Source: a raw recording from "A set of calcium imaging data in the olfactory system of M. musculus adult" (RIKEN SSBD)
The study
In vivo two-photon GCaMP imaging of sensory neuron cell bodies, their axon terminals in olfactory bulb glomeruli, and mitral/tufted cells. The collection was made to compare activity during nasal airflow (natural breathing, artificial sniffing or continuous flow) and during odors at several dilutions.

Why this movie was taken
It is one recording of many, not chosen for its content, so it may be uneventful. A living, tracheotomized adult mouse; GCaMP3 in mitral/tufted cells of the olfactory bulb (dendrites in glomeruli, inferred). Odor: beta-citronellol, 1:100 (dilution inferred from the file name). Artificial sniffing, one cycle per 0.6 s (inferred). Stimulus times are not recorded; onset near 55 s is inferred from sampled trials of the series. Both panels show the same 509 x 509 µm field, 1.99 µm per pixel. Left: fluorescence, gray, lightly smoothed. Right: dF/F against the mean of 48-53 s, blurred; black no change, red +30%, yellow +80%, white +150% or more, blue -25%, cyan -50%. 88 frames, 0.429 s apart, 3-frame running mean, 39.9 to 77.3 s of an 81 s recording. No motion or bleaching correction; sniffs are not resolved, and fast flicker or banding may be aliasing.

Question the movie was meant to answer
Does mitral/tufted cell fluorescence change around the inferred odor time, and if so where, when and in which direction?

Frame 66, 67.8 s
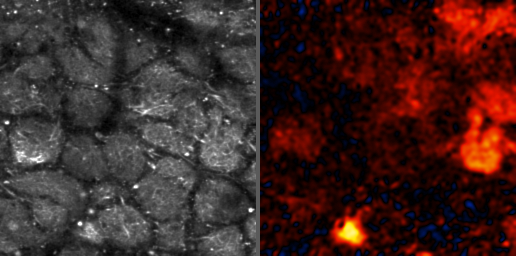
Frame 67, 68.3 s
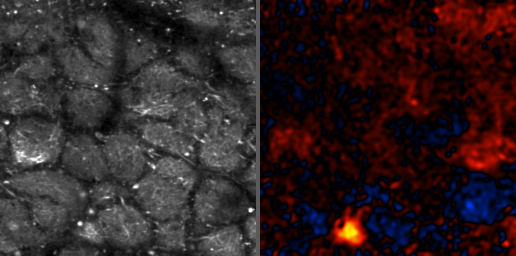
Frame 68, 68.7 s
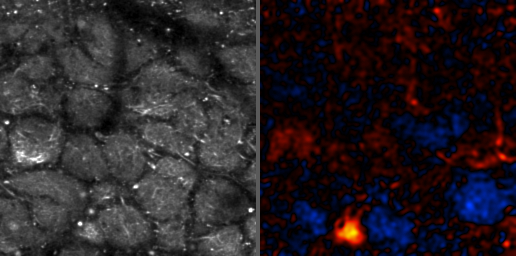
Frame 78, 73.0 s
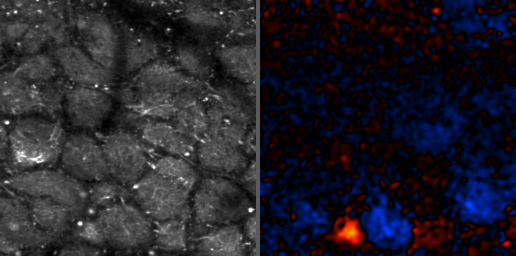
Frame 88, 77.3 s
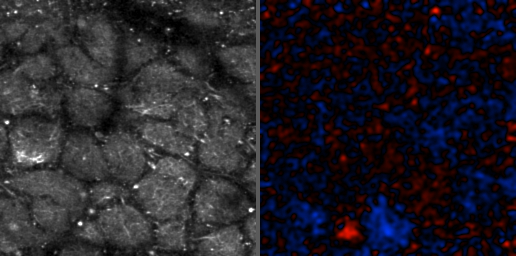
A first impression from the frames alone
After-odor fall below rest does not scale with the preceding excitation. Seen: four previously excited glomeruli fall about 7-15% below rest from 68.3 s, fill out to sharp glomerular edges and stay low for up to about 9 s. The branching-dendrite glomerulus, excited only about 35%, falls to about -14%. The large leader, at or above 150%, merely returns near baseline. Glomeruli that never responded stay near rest. Inference: bleaching, or a blood-volume artefact growing with activity, should hit the leaders hardest, so these explain the pattern poorly. The two deepest dippers also fluctuate most before odor. Loss of an ongoing, airflow-driven input, through adapted receptor neurons or presynaptic inhibition, is therefore as plausible as postsynaptic inhibition.

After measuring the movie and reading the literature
Four excited glomeruli dim when a smell ends
When a smell of about 13 seconds ends, 4 of 15 excited clusters of smell-relay neurons in one mouse brain field dim clearly below rest in all three recordings, and the strongest responders are not the ones that dim most.

The tests that would identify the cause could not be run: airflow off, receptor-terminal imaging, drug block, blank trials, or a calcium-independent channel. What follows is about the pattern, in one field and one odor.

When the odor ends near 67.5 s, four of fifteen excited glomeruli settle more than 8% below rest in all three trials, against none of nine non-responders. They are the four the first reader named. In the main movie they fall 19, 16, 12 and 9% on the gray panel, or 6-12% on the colour panel with its different offset. In all twelve glomerulus-trials the post-odor mean is below every single pre-odor frame; G, H and I, and the non-responder V, also do this, with smaller dips. The dip starts within about a second and outlasts the record. Drift predicts at most 0.6%. Smoothing and display scaling can alter size, not create a nine-second fall.

The dip is not mainly set by how strongly a glomerulus responded. Within trials, rho with peak is about -0.1, and the large leader peaks at 250% but falls 1-3%. But the interval is wide (-0.78 to 0.35), and once restlessness and fading are allowed for, peak regains a partial correlation of -0.59. Residual excitation could hide dips in leaders. Independence from peak is therefore not shown.

Across fourteen excited glomeruli, depth is better related to pre-odor fluctuation (rho -0.72, p 0.003) and to fading during odor (0.60, p 0.02). The first survives leaving out any one glomerulus and redrawing the outlines. Much speaks against reading it as silencing of resting activity. Without the four named glomeruli it is not significant (p 0.13). It is absent in small image blocks. The most restless glomerulus dips inconsistently, and quiet ones can dip. Fluctuation falls after odor in the deepest dippers, but also in three of nine non-responders. Withdrawal of ongoing activity remains my best inference at about 50%. Receptor adaptation, presynaptic or postsynaptic inhibition, and intrinsic after-effects remain open, blood volume is not excluded, and the airflow idea is untested.

Post-odor suppression of odor-excited mitral/tufted glomeruli is already published (PMC13066794), and so is airflow-dependent basal activity that differs between glomeruli (PMC13116878). What is left is a per-glomerulus comparison of dip with response, fading and restlessness, not found in the passages read. The source paper could not be opened. This is a repeatable new case of a known effect, with a thin lead about its size.

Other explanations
1. Particular mechanism: post-odor synaptic inhibition, intrinsic after-hyperpolarisation, or receptor/presynaptic adaptation. Untested and not separable; these are versions of the account above or can act without a resting-activity limit. Published authors argue sensory adaptation alone is insufficient. Simple proportionality to excitation fits poorly: E, G and H peak at 179-279% but dip 2-5%.

2. Residual excitation masks dips in leaders, so that dip may partly scale with peak after all. 25%. For: F is still +28 to +37% in the last 3 s; late/peak correlates with dip; partial correlation with peak is -0.59. Against as a full account: E, G and Q flatten near baseline without reaching A-D.

3. Blood-volume absorption. 15%. For: glomerulus-shaped and prolonged; the fall in fluctuation is non-specific and does not argue against it. Against: full within 1-2 s of the fall, and not deepest in the most active glomeruli. No reference channel, so not excluded.

4. Bleaching, motion or focus. Under 5%. Non-responders lie at -3.8 to +3.4%; predicted motion effect at most 0.6%. V's -3 to -5% sets the likely size of nonspecific effects.

5. Baseline taken on a high fluctuation. Under 2%: pre-odor means are near 0 and 3 of 3 trials agree.

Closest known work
Nearest: PMC13066794 (opened in parts). Awake Thy1-GCaMP6f mice, mitral/tufted glomerular dendrites. Same: ON-responding glomeruli are suppressed after odor offset, persistently. Differs: awake, 5-s odors, population vectors; passages read do not relate depth to peak, fading or resting fluctuation; mechanism left open. What is left as new here is only that per-glomerulus comparison, in one field.

PMC13116878 (opened in parts): glomerulus-specific basal activity, driven partly by receptor spiking and airflow; active glomeruli fluctuate; decreases possible. Differs: ratiometric sensor, awake; no short post-odor dip found in passages read.

PMC4585128 (opened in parts): a 30-s odor reduces later glomerular responses for minutes through reduced peripheral input; tests responses, not resting level.

PMC5719977 (opened in parts): mitral-cell adaptation to continuous odor; no offset result found in passages read.

PMC11908152 (opened in parts): suppression during odor versus concentration, not after offset.

PMC3610170 and PMC4672005, opened in parts: mitral/tufted dynamics and adaptation; no undershoot found in passages read.

Patterson et al. 2013, PNAS, "odor afterimage": seen only in a reference list, not opened.

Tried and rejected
- Motion, drift and lucky baseline: rejected as the cause of A-D.
- Loss of fluctuation as evidence for silencing: dropped, because 3 of 9 non-responders show it too.
- Resting "floor" or ceiling: dropped. A-D fall below their lowest resting frames, and quiet glomeruli dip.
- SD link in 8x8 blocks: not reproduced (-0.01 to -0.20). The late/peak link was (+0.46 to +0.55), but a shared slow tail could produce part of it.
- SD link without A-D: not significant (p 0.13). Within the 9 non-responders: none (0.13, p 0.73).
- Shared pre-odor rhythm in A, B, C, D, O: not established.
- Data processing: the 3-frame mean smooths timing and lowers SD but cannot create a 9-s dip. Gamma, 8-bit display and offset change percentages, not the sign. Gray and colour panels share the same raw data and give the same rank relations (SD -0.72, peak -0.27). The excerpt hides recovery. Sniff locking is not testable.
- One script failed on a syntax error and was rerun as a check.

